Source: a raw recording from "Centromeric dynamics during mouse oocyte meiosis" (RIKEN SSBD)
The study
The dataset holds confocal time-lapses of mouse oocytes in meiosis, covering SUMO, PIAS ligases, Sgo2 and PP2A at centromeres, and centromeric cohesion.

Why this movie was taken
It is one of several recordings of oocytes expressing a construct known only from its folder name, UBC9, the SUMO-conjugating enzyme; related sets follow tagged SUMO2 and SUMO3. It was not picked for what it shows and may be uneventful. Green is probably tagged UBC9; magenta is unnamed here but probably H2B-mCherry, marking chromosomes. Overlap of the two looks whitish. It is one of two recordings in the session, probably consecutive parts. There are 15 frames about 9.41 min apart, 0 to 131.7 min, counted from the start of the recording; the meiotic stage at the start is not recorded. The single panel is 30 µm wide, 0.085 µm per pixel. Each frame is a maximum projection of 10 planes 2.7 µm apart, so depth is lost. Images are smoothed, gamma 0.8, with fixed contrast per channel; a weak channel can show mostly background. Bleaching is uncorrected, and jumps of the whole field are probably microscope re-centring.

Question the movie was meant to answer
Where is the green UBC9 signal relative to the chromosomes, and does its distribution or brightness change over time?

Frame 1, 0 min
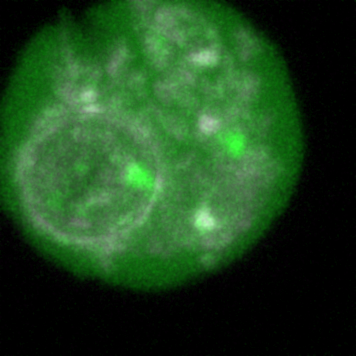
This is the nucleus, or germinal vesicle, of a mouse oocyte still in prophase I. The sharply bounded body is about 25 µm across, far smaller than a whole oocyte (about 80 µm), and the surrounding cytoplasm is nearly dark. UBC9 is the sole E2 enzyme for SUMO: it takes activated SUMO from the E1 and, often helped by ligases such as PIAS, attaches it to target proteins, including chromatin and centromere proteins. The recording asks whether this enzyme stays with chromosomes, and whether it would redistribute if meiosis resumes and the nuclear envelope breaks down.

The probable UBC9 signal fills the nucleoplasm, so most of the tagged protein appears to be nuclear. The probable H2B signal shows uncondensed chromatin, with a shell around the large, roughly 12 µm nucleolus, as in oocytes at or nearing the surrounded-nucleolus state. Compact chromatin clumps, probably chromocentres of clustered pericentromeric DNA, also carry UBC9. The two strongest UBC9 foci, however, contain little chromatin signal; one overlies the nucleolar edge, though projection hides its depth. They are probably nuclear bodies: endogenous UBC9 has been reported in nuclear speckles of mouse oocytes, but overexpression could also produce aggregates.

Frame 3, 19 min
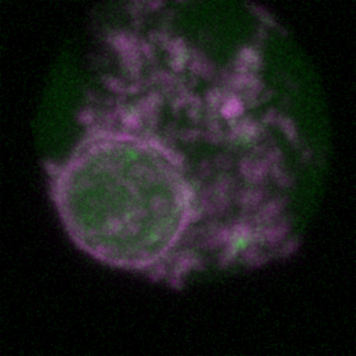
The nucleus has abruptly lost most of its UBC9, most likely because the nuclear envelope became permeable as meiosis resumed. The enzyme still filled the nucleoplasm at 9 min, with only the focus at the nucleolar edge weaker; by 19 min the nucleoplasm is down to about a quarter, though still clearly above cytoplasm and sharply bounded, so the envelope still holds some enzyme back. The cytoplasm brightens slightly at the same time, as expected if UBC9 escapes into an oocyte with roughly 30 times the nuclear volume. Bleaching or changed acquisition settings are unlikely causes, because sister oocytes from the session empty at other times.

Chromatin keeps its layout and now forms denser clumps and strands separated by clearer spaces, consistent with early condensation. The losses are unequal: chromatin was about twice as bright in UBC9 as the nucleoplasm and is now about three times brighter, and the nucleolus, previously dimmer than the nucleoplasm, is now brighter. Most UBC9 was therefore mobile, but a part is held on chromatin and in or around the nucleolus. The focus away from the nucleolus is gone, the one at its edge leaves at most a weak patch, and a small focus remains at a chromatin clump. The nucleolus and its chromatin shell persist, so nuclear disassembly is incomplete.

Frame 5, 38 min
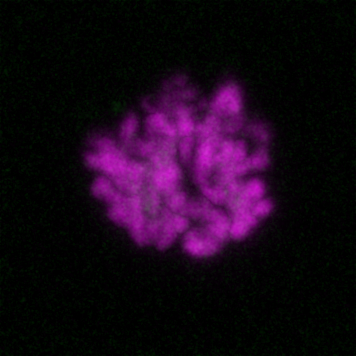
The nuclear envelope has broken down and the chromatin is condensing into meiotic chromosomes. By 28 min the bounded UBC9 haze and the nucleolus were gone, and the chromatin shell had collapsed into the chromosome mass, so final breakdown came between 19 and 28 min. Rising CDK1 activity probably drives these changes.

The chromatin draws in from about 24 to 16 µm across, and its H2B signal brightens as histones become more concentrated. By 38 min the ragged strands are thick, smooth lobes, probably condensing bivalents, still too crowded to count. Cytoskeletal forces may help gather them, but are not labelled.

UBC9 stays on the chromosomes after the soluble pool has gone. At 28 min it covers essentially the whole chromatin mass, far above the cytoplasm, strongest where the nucleolus had been and in a few foci. By 38 min the signal has fallen by nearly half and the foci have faded, yet it still follows the outline of the chromosomes. UBC9 therefore leaves chromatin more slowly than nucleoplasm, probably because it is bound to substrates, ligases or SUMO there, and is progressively released as the chromosomes condense.

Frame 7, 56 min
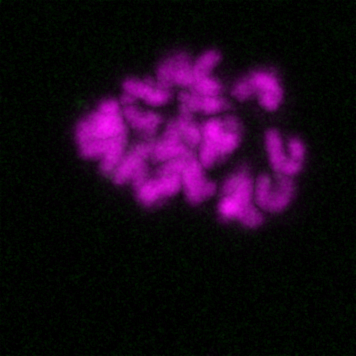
The crowded chromatin is resolving into separate bivalents (paired homologues), so the oocyte is now in early prometaphase I, about 30 minutes after envelope breakdown. At 47 min, curved chromosomes emerge from the edge of the mass. By 56 min, several are separate U shapes about 3 µm across, probably homologues still joined by chiasmata, though projection obscures their linkage. Condensin-driven compaction probably shortens and smooths them, and the brighter H2B signal fits denser packing, although overlap adds to it.

The bivalents also spread apart, reversing the earlier gathering: the group widens from about 16 to 20 µm, mainly along one axis, while the opposite side stays clumped. Growing microtubules probably push or carry them outward: in other mouse oocytes, timely separation of the chromosomes depends on an apolar microtubule mass [PMC4501430]. No spindle is labelled here and no plate has formed.

UBC9 keeps leaving the chromosomes, falling from its level at 38 min to under half by 47 min and a third by 56 min. What remains is a faint haze that still follows the bivalents, with no centromere-like foci. Because H2B holds its brightness and the cytoplasm does not dim, release from chromatin is more likely than bleaching alone.

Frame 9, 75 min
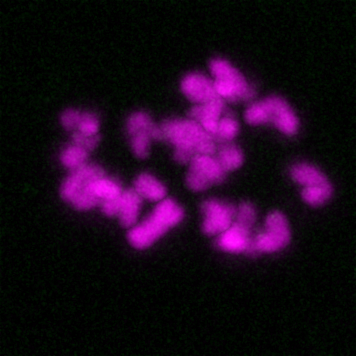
The bivalents are moving farther apart in prometaphase I, about 50 minutes after envelope breakdown. The group widens from about 20 to 22 µm by 66 min, then to 24 µm at 75 min, while gaps open inside it and the clump at one end loosens into smaller units. In other mouse oocytes, a growing ball of microtubules carries bivalents outward onto its surface before they form a belt around the spindle. A similar process is probably acting here: many bivalents lie around the periphery, and the remaining central group could sit above or below the space in this projection. Spindle and kinetochores are unlabelled, so this remains a guess.

The bivalents have also become stubbier and more smoothly outlined, consistent with continued compaction. An outlying U shape looked rod-like by 66 min, probably because it turned. There is no metaphase plate and no visible homologue separation.

UBC9 persists only as a faint haze over the bivalents, about an eighth of its level at 28 min and still slowly falling. Individualizing the bivalents brings no visible re-recruitment, including to centromeres.

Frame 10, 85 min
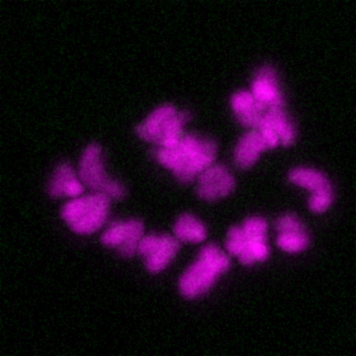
The bivalents are redistributing toward a ring- or shell-like arrangement, about an hour after envelope breakdown, as prometaphase I continues. The group is about 24–25 µm long and the area it covers barely grows, so the change is mainly one of arrangement. The central group has parted from its neighbours at one end, and the crowded side has opened into a curved row of mostly distinct bivalents. A rod-shaped bivalent and its small neighbour move 5–6 µm together in nearly the same direction, while a curved bivalent on the opposite edge hardly moves, so the group is rearranging rather than simply drifting.

This fits bivalents carried over the surface of a growing microtubule ball, singly or in small groups, probably by motors and polymer pushing, and weakens simple uniform expansion. The central group may lie on the near or far face of that ball. The arrangement could precede a prometaphase belt, but depth and spindle axis are unknown.

UBC9 remains only as a faint haze over the bivalents, close to its level 10 minutes earlier.

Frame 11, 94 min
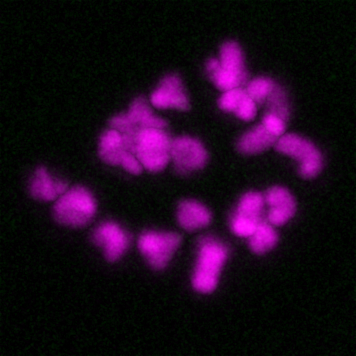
The bivalents keep moving individually around an increasingly open centre, in prometaphase I about 70 minutes after envelope breakdown. The group grows only slightly, to about 25 by 18 µm along its own axes, but its members move unequally. Much of the former central group and the curved bivalent on the opposite rim shift about 3 µm in roughly the same direction, while the row along the near side hardly moves and a rod-shaped bivalent there turns partly in place. This fits sliding or turning over a shell better than uniform expansion. Microtubule motors probably drive it, although whole-shell rotation could contribute.

One bivalent has separated from the central group, while another from the nearby rim has probably joined it, or overlaps it in projection. About 20 units can now be roughly distinguished, matching the mouse's 20 bivalents and giving no sign of homologue separation. No metaphase plate has formed.

The UBC9 haze over the bivalents is still just above its surroundings, with no lasting centromere-like foci.

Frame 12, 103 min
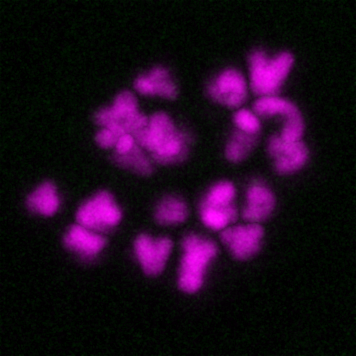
The outward spread of the bivalents has nearly stopped, but they keep changing places in prometaphase I, about 80 minutes after envelope breakdown. Along its own axes the group measures roughly 26 by 18 µm, and the area it covers grows by only a few percent, so outward transport is probably giving way to sliding over a shell of roughly fixed size.

Neighbours move differently. Three bivalents on one side shift together about 1.5–3 µm inward, while the V-shaped bivalent opposite, if correctly matched, has moved about 3.5 µm away from the central group. Two bivalents along the near rim draw close together, and a triangular one beside them barely moves. Such mixed directions rule out simple drift and favour motors acting on individual bivalents, although some shell rotation is possible. The V and heart outlines probably come from bivalents turning to show both arms, not from homologues parting. No belt or plate is evident in this projection.

UBC9 on the chromosomes has reached a faint floor, about a tenth of its level at 28 min, that no longer follows the brightness of individual bivalents. Out-of-focus light or spill-over from H2B could account for it.

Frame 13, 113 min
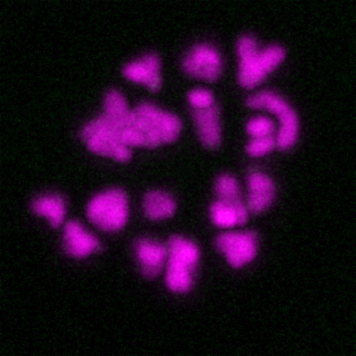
The bivalents keep rearranging over a shell of nearly constant size in prometaphase I, about 90 minutes after envelope breakdown. The group is still about 26 µm long and 19 µm wide along its own axes, without renewed expansion.

Movement is fastest on one side. A round bivalent and a rod with a bright tip each travel about 3–3.5 µm in a similar direction, and the rod turns by roughly 30 degrees. Its tip and shaft stay together, so they probably belong to one bivalent tilted in depth. The curved bivalent beside them barely moves, while a two-lobed unit shifts nearly 3 µm into its concave side. The opposite half mostly moves about 1 µm or less, and its heart-shaped bivalent becomes compact, probably by turning. Motor-driven sliding with some local rotation of the microtubule array could explain this. Neither a plate nor homologue separation is evident.

The faint UBC9 floor over the chromosomes is unchanged, with no sign of renewed binding.

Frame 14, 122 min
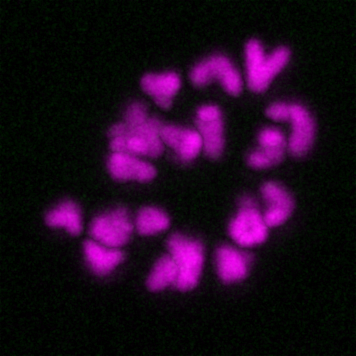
The bivalents are mainly turning and locally regrouping in prometaphase I, about 100 minutes after envelope breakdown, while the shell they probably lie on keeps its size (roughly 26 by 18 µm along its own axes). Most share a shift of about 1.5 µm in one direction, which could be movement of the whole assembly or the oocyte. Beyond it, many move about 1–1.5 µm relative to one another, so sliding looks slower than the fastest movements in the previous interval.

The central group is loosening: an elongated bivalent now has a clear boundary from its neighbours, and a tapered one with a bright end extends to the rod. The round bivalent now shows a curved arch, probably because it turned side-on, with both arms still connected. Microtubule forces on individual kinetochores or arms could produce such turning, but neither is labelled. The open centre persists, yet depth is lost, so a prometaphase belt cannot be confirmed. Homologues show no sign of separating.

UBC9 over the chromosomes stays at the same faint floor.

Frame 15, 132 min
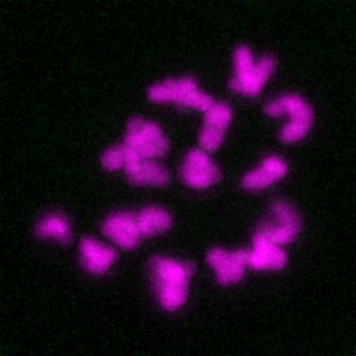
The bivalents speed up again in prometaphase I, about 110 minutes after envelope breakdown, while their shell-like arrangement stays roughly 26 by 19 µm along its own axes. The tapered bivalent leaves the central group, moves about 2.5–3 µm into the open centre and becomes rounder, probably by turning end-on. A bright bivalent on the far rim moves a similar distance outward, while the rod and some near-side bivalents barely shift. Such mixed motion fits motors sliding bivalents over a microtubule ball, with the tapered one perhaps on its near or far face. The two-lobed bivalent turns into a rod. The arch can no longer be picked out, probably because it overlaps the former triangle, not because homologues parted.

By the last frame there is no visible belt or plate. In other mouse oocytes congression into a belt starts only about 2 h after envelope breakdown [PMC4501430], so this is not evidence of a defect.

Across the recording, UBC9 leaves in two stages: the soluble nuclear pool is lost around envelope breakdown, while a chromatin-associated pool fades over the next half hour or more to a faint floor, without visible return to chromosomes or centromeres. The cytoplasmic signal meanwhile creeps up, perhaps through continued synthesis, so bleaching does not dominate.

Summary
UBC9, the SUMO E2 enzyme, is probably the tagged protein here, and the probable H2B signal follows the chromosomes as this mouse oocyte leaves prophase arrest. At 0 min UBC9 fills the germinal vesicle and two bright bodies, while uncondensed chromatin surrounds the nucleolus. Between 9 and 19 min the nucleoplasm loses about three quarters of its UBC9, probably through an increasingly permeable envelope, while chromatin and the nucleolar region retain more. Between 19 and 28 min the envelope breaks down and the nucleolus disappears, probably because CDK1 activity rises; UBC9 then remains over the whole chromatin mass and fades through about 56 min. Chromatin gathers from about 24 to 16 µm across by 38 min and condenses, probably aided by condensin. Bivalents resolve by 56 min, then spread to about 25 µm by 85 min, probably carried outward by a growing, unlabelled microtubule ball. From 94 to 132 min they slide and turn individually within a group of nearly constant size, about 26 by 18–19 µm. The oocyte remains in prometaphase I, with no visible plate or homologue separation.

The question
The movie answers it in part. At 0 min UBC9 is mainly nucleoplasmic, about twice as bright over chromatin, but its two brightest bodies are not enriched in chromatin. Its distribution and brightness then change in two stages. The soluble pool falls to about a quarter by 19 min, still above cytoplasm, and is gone by 28 min. A chromatin-associated pool then covers the chromosomes, falling by nearly half by 38 min, to about a quarter at 47 min and a fifth at 56 min. A faint haze following the bivalents continues to about 94 min, then flattens at roughly a tenth, where spill-over from H2B or out-of-focus light cannot be excluded. No lasting centromere-like foci appear. Sister oocytes show the same sequence, starting at different times in the session, and the cytoplasm brightens slightly rather than dimming, so bleaching or an acquisition change is an unlikely main cause. Projection makes overlap imperfect evidence for binding, the movie does not measure SUMOylation, and brief contacts could be missed.

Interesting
1. The nucleoplasm empties by 19 min while the nucleolus and its chromatin shell persist until 19–28 min, and the remaining UBC9 is still sharply bounded. The envelope may leak before full disassembly, or regulated export may act first. I am moderately confident in the order, less in the cause. Fluorescent dextrans with a lamin marker, imaged every minute, would test this.

2. UBC9 outlasts its soluble pool on chromatin and in the nucleolar region, whereas the chromatin-poor bodies largely vanish by 19 min. SUMO and some of its partners have been reported in the nucleolus and pericentromeric heterochromatin of mouse oocytes [PMC9194678], which could retain the enzyme; slow exchange or overexpression are alternatives. The bodies may be nuclear speckles, where UBC9 gathers in transcriptionally silent mouse oocytes [PMC9194678]. The retention is clear, the mechanism uncertain. Photobleaching recovery, a catalytically dead UBC9 and endogenous staining would help.

3. One bivalent cluster stays inside the ring from 85 to 132 min, although one member leaves by the end. It may lie on the near or far face of the shell, or its members may be held together, perhaps by pericentromeric contacts. Confidence is low. Finer optical sections with labelled kinetochores and microtubules would distinguish these.

